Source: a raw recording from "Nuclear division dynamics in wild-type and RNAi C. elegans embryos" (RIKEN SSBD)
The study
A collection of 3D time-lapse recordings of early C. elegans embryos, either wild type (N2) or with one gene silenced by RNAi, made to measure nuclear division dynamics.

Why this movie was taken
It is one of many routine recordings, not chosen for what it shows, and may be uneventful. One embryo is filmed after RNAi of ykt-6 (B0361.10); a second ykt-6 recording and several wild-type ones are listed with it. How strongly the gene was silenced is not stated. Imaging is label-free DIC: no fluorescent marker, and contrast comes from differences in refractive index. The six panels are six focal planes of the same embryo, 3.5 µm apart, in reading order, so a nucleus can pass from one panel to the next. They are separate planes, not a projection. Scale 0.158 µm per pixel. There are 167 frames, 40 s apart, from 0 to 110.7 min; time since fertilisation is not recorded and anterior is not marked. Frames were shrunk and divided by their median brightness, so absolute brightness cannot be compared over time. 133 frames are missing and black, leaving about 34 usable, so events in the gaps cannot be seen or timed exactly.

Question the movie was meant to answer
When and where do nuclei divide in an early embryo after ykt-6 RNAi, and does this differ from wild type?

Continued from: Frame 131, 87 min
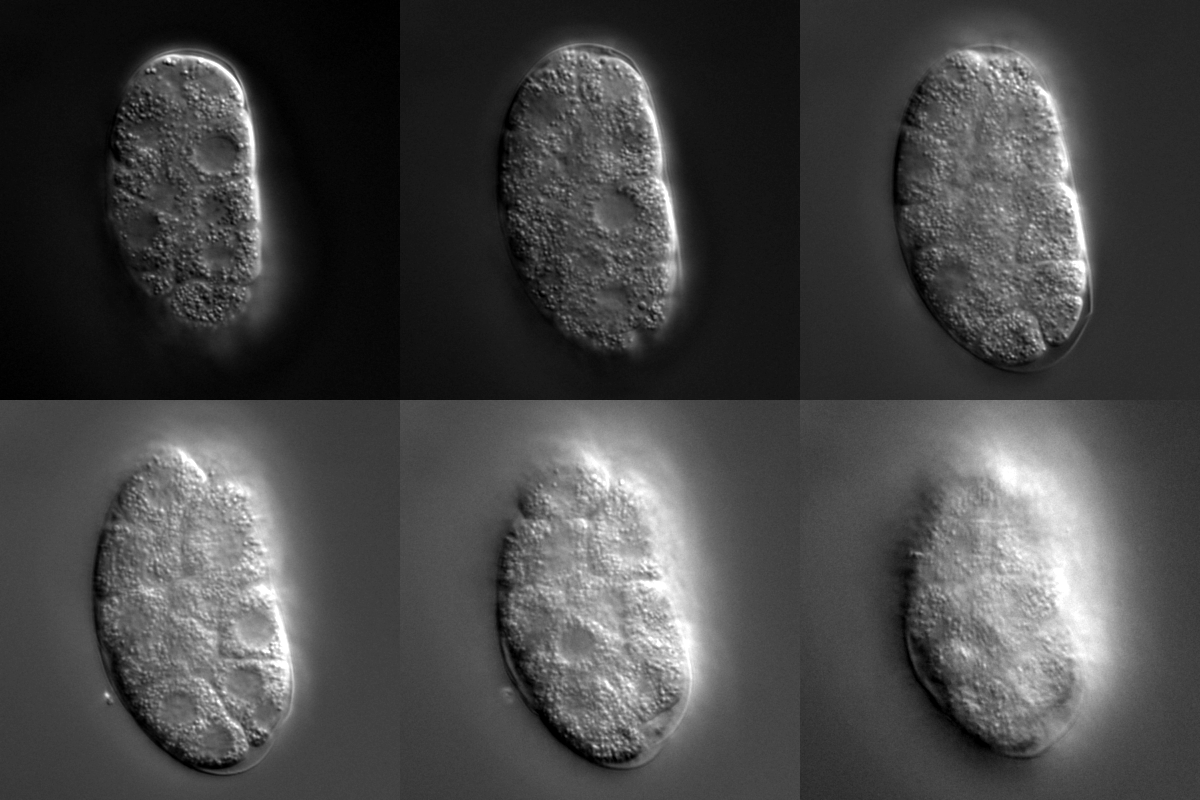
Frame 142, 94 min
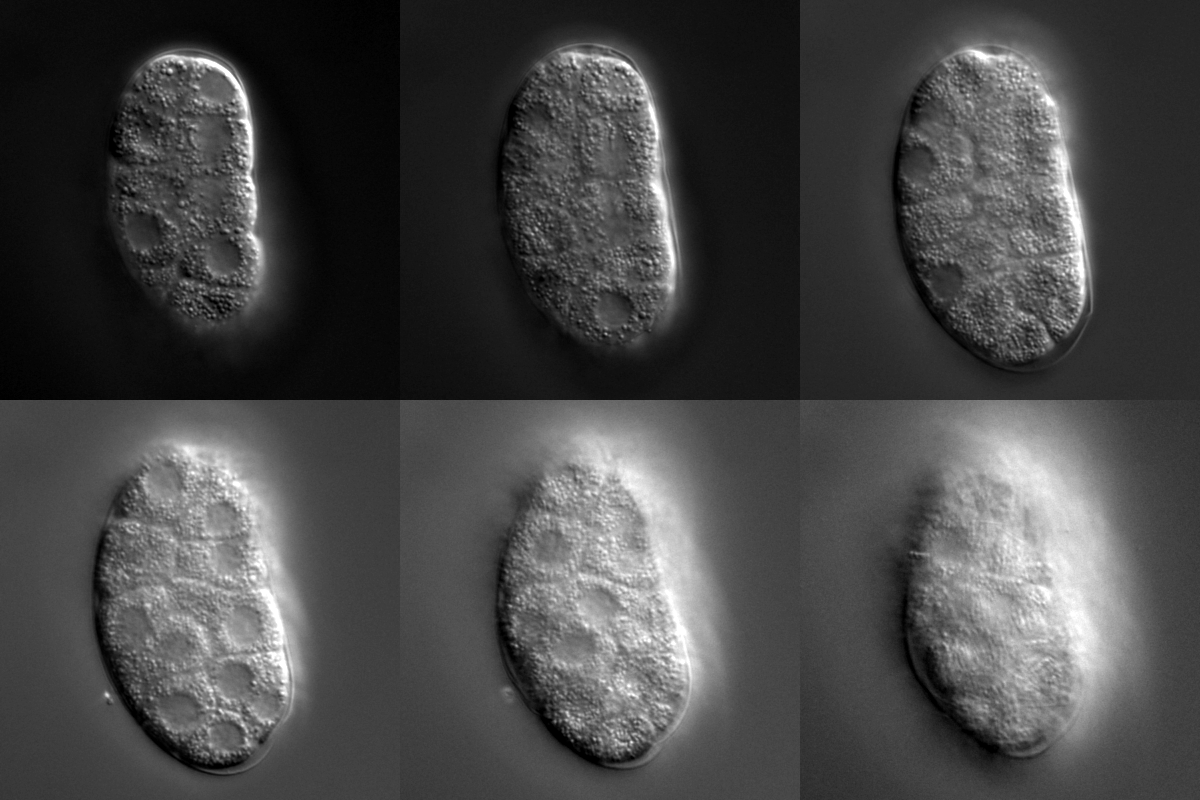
The AB descendants have finished the round begun at 87 min, while the next ventral group, probably the MS daughters, is in mitosis. Soft zones from the anterior tip to mid-embryo were still small at 91 min and are now round, bounded nuclei, some in close pairs, and new membranes cross the middle and deeper planes. Envelope re-formation and cytokinesis therefore succeeded again, supporting roughly sixteen AB cells, though I cannot count them all.

The two large ventral nuclei in the shallow planes stayed round through 91 min. By 94 min both had lost their outlines, and each of the two cells, separated by a clear boundary, holds its own yolk-free zone stretched along the embryo's length, probably a spindle; no furrow is certain. Their near-simultaneous entry, several minutes behind AB, fits the wild-type order.

Two more posterior ventral cells keep enlarged, bounded nuclei and could be Ea and Ep, whose cycle lengthens before gastrulation in wild type. These nuclei lie about 8 and 11 µm in from the ventral surface, and the cells still reach it, so ingression has not visibly begun. P3 division remains unresolved.

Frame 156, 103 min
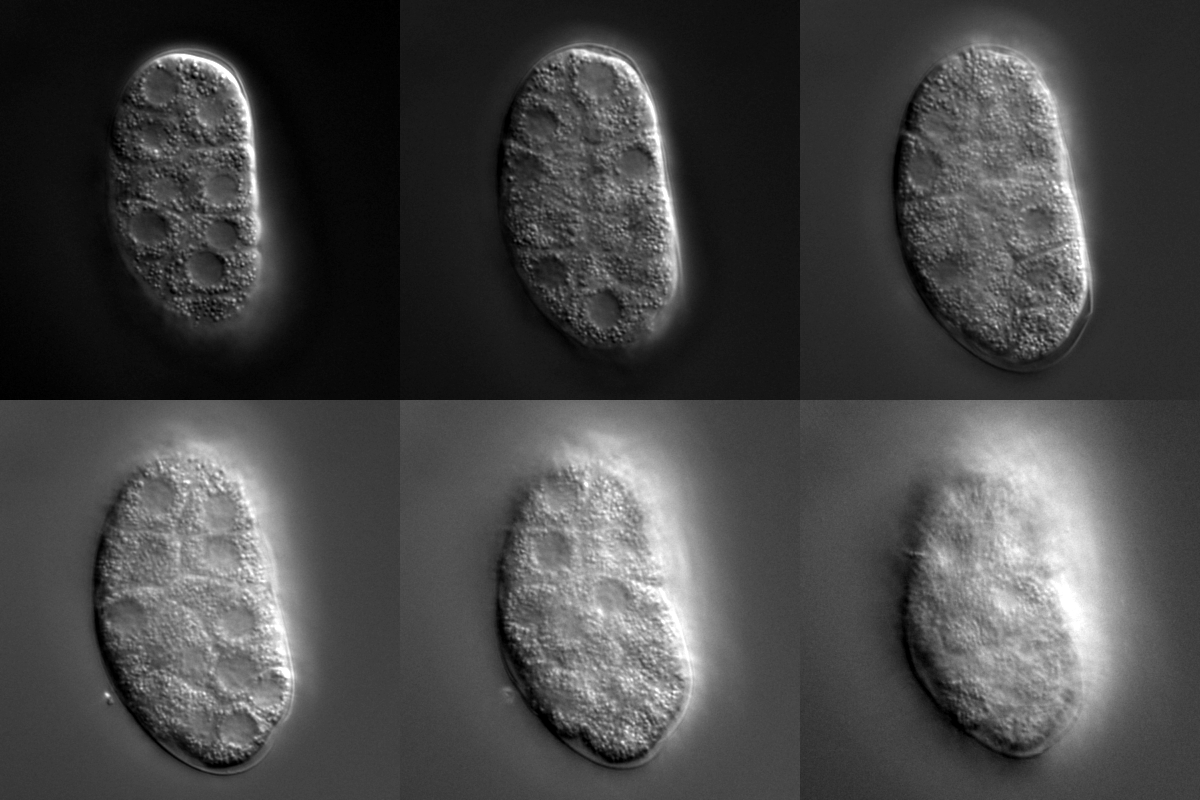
The MS daughters have divided, while the C daughters now seem to be taking their turn. The two ventral spindle zones of 94 min had parted by 96 min, when new notches cut into the ventral surface and small clear zones lay on either side; by 103 min small, round nuclei lie along the ventral flank in the shallow and middle planes. The cleavage is therefore placed at about 96 min, although individual daughters cannot be named. The AB descendants keep bounded nuclei from the anterior tip to mid-embryo, so most are probably in interphase.

In deeper dorsal-posterior cells, large nuclei have given way to faint, ragged clear zones, fitting mitosis in Ca and Cp, which follow the MS daughters in wild type. Displacement between planes remains possible.

The posterior ventral nuclei assigned to Ea and Ep remain large, consistent with their longer cycle. They lie about 9 and 10 µm in from the ventral surface, as they did within about a micrometre at 94 min, so neither cell has begun to sink inward. P3's division is unresolved, and cytokinesis shows no obvious *ykt-6* defect.

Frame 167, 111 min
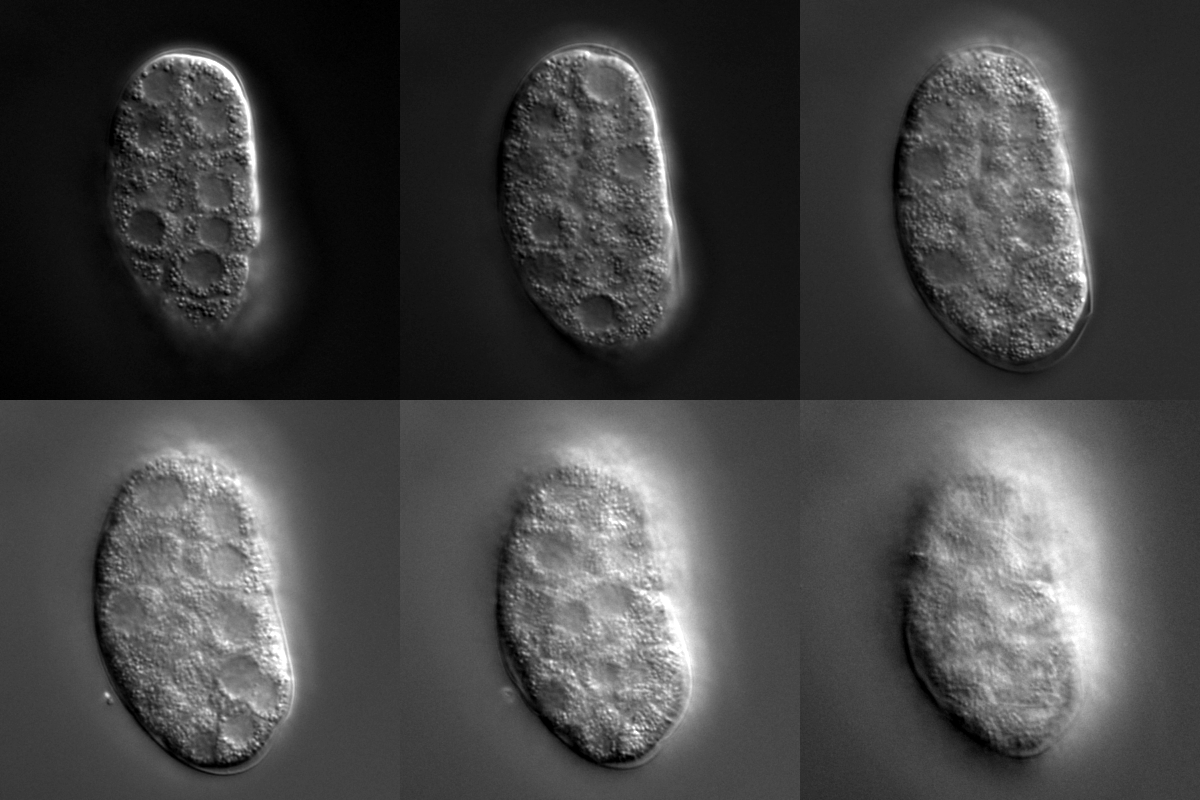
The dorsal-posterior C daughters have probably finished dividing, while most AB descendants remain in late interphase or prophase. The ragged zones assigned to dividing Ca and Cp were followed at 109 min by new clefts in the deepest posterior planes. Those clefts have softened by 111 min, and several small clear zones lie nearby. That sequence fits furrowing, nuclear re-formation and relaxation, although displacement between planes remains possible.

Many AB nuclei are still bounded, and some have enlarged. A few in the shallowest plane have blurred or shrunk, perhaps the first entering the next AB round, but no furrow confirms it.

The presumed Ea and Ep nuclei remain large, about 8 and 11 µm in from the ventral surface, unchanged since 94 min. In wild type these cells start gastrulation at the 26-cell stage (PMC3583717), roughly the stage reached here, and in one wild-type embryo of this series the matching nuclei sank about 5 µm within 15 minutes of the MS daughters entering mitosis. Ingression is therefore absent and may be late, if the cells are named correctly. A sharper membrane now bounds the posteriormost of these cells, but P3's division is unresolved. The record ends with lineage-specific divisions continuing in normal order.

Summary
The early embryo divides on lineage-specific clocks. Polarised cortex and dynein-driven spindles set unequal cleavages, and daughters inherit different cell-cycle speeds. At 0 min the pronuclei were apart during pseudocleavage; by 2 min they had met and the cortex had relaxed. An anterior–posterior spindle was present at 9 min, and the cell was dividing unequally into AB and P1 at 11 min. AB cleaved at about 27 min; P1 followed between 29 and 33 min, giving four cells in the normal diamond. ABa and ABp divided with skewed axes at about 45 min, then EMS by 51 min. P2 probably divided by 63 min, when the AB lineage was completing its next cleavage. MS and E probably divided by 76 min, and another AB round was under way at 87 min. The presumed MS daughters cleaved at about 96 min and the C daughters followed at 103–111 min. Nuclei repeatedly re-formed and membranes partitioned the cells, so membrane traffic met these demands.

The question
This movie answers it partly. Divisions of AB, P1, ABa, ABp and EMS are placed well and timed to a few minutes; later ones are bracketed by gaps of up to 13 minutes and named by position only, and P3's division is unresolved. Where nuclei divide, and in what order, matches four wild-type embryos of the same series. When they divide does not: AB cleaves 16 min after the zygote (wild type 12–14), and after AB's cleavage come ABa/ABp at 17–18 min (13–14), EMS at 22–24 (17–18), the next AB round at about 36 (27–29) and the following one at about 60 (43–46). Every interval is stretched roughly 1.2–1.4-fold. The second *ykt-6* embryo reached the same two later AB rounds about 27–31 and 46–48 min after AB, near wild-type pace, with its AB furrow inferred between sparse frames. The slowing is therefore not a consistent effect of *ykt-6* RNAi; cooler recording, this embryo, or unequal knockdown could explain it. Temperature and knockdown are unrecorded, and maternal protein may persist, so YKT-6 is not shown to be dispensable.

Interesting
1. The AB daughters divided with skew at 45 min, deeper nuclei lying 4–5 µm anterior to shallow ones, and the offset persisted at 48 min. A wild-type embryo in the same orientation shows the same handedness, which suggests that chiral cortical flow (PMC7394549) survived. Confidence is high for skew and handedness, lower for the cause. Imaging NMY-2::GFP flows would test it.

2. The first two furrows were most advanced in the deeper planes (11–12 and 27–29 min). Rings probably close from one side, as in the wild-type zygote, where anillin limits myosin on the ring (PMC12013513). Confidence is moderate. Embryos with labelled membrane and anillin, with and without compression, would test it.

3. The presumed Ea and Ep nuclei stayed about 8 and 11 µm from the surface from 94 to 111 min, while in one wild-type embryo the matching nuclei sank 5 µm soon after the MS daughters divided. Ingression may be late even allowing for the slow clock, perhaps through altered membrane traffic. Confidence is low: identities are inferred and only one wild type was measured. Longer recordings with an END-3 or END-1 reporter and temperature-matched controls would decide.

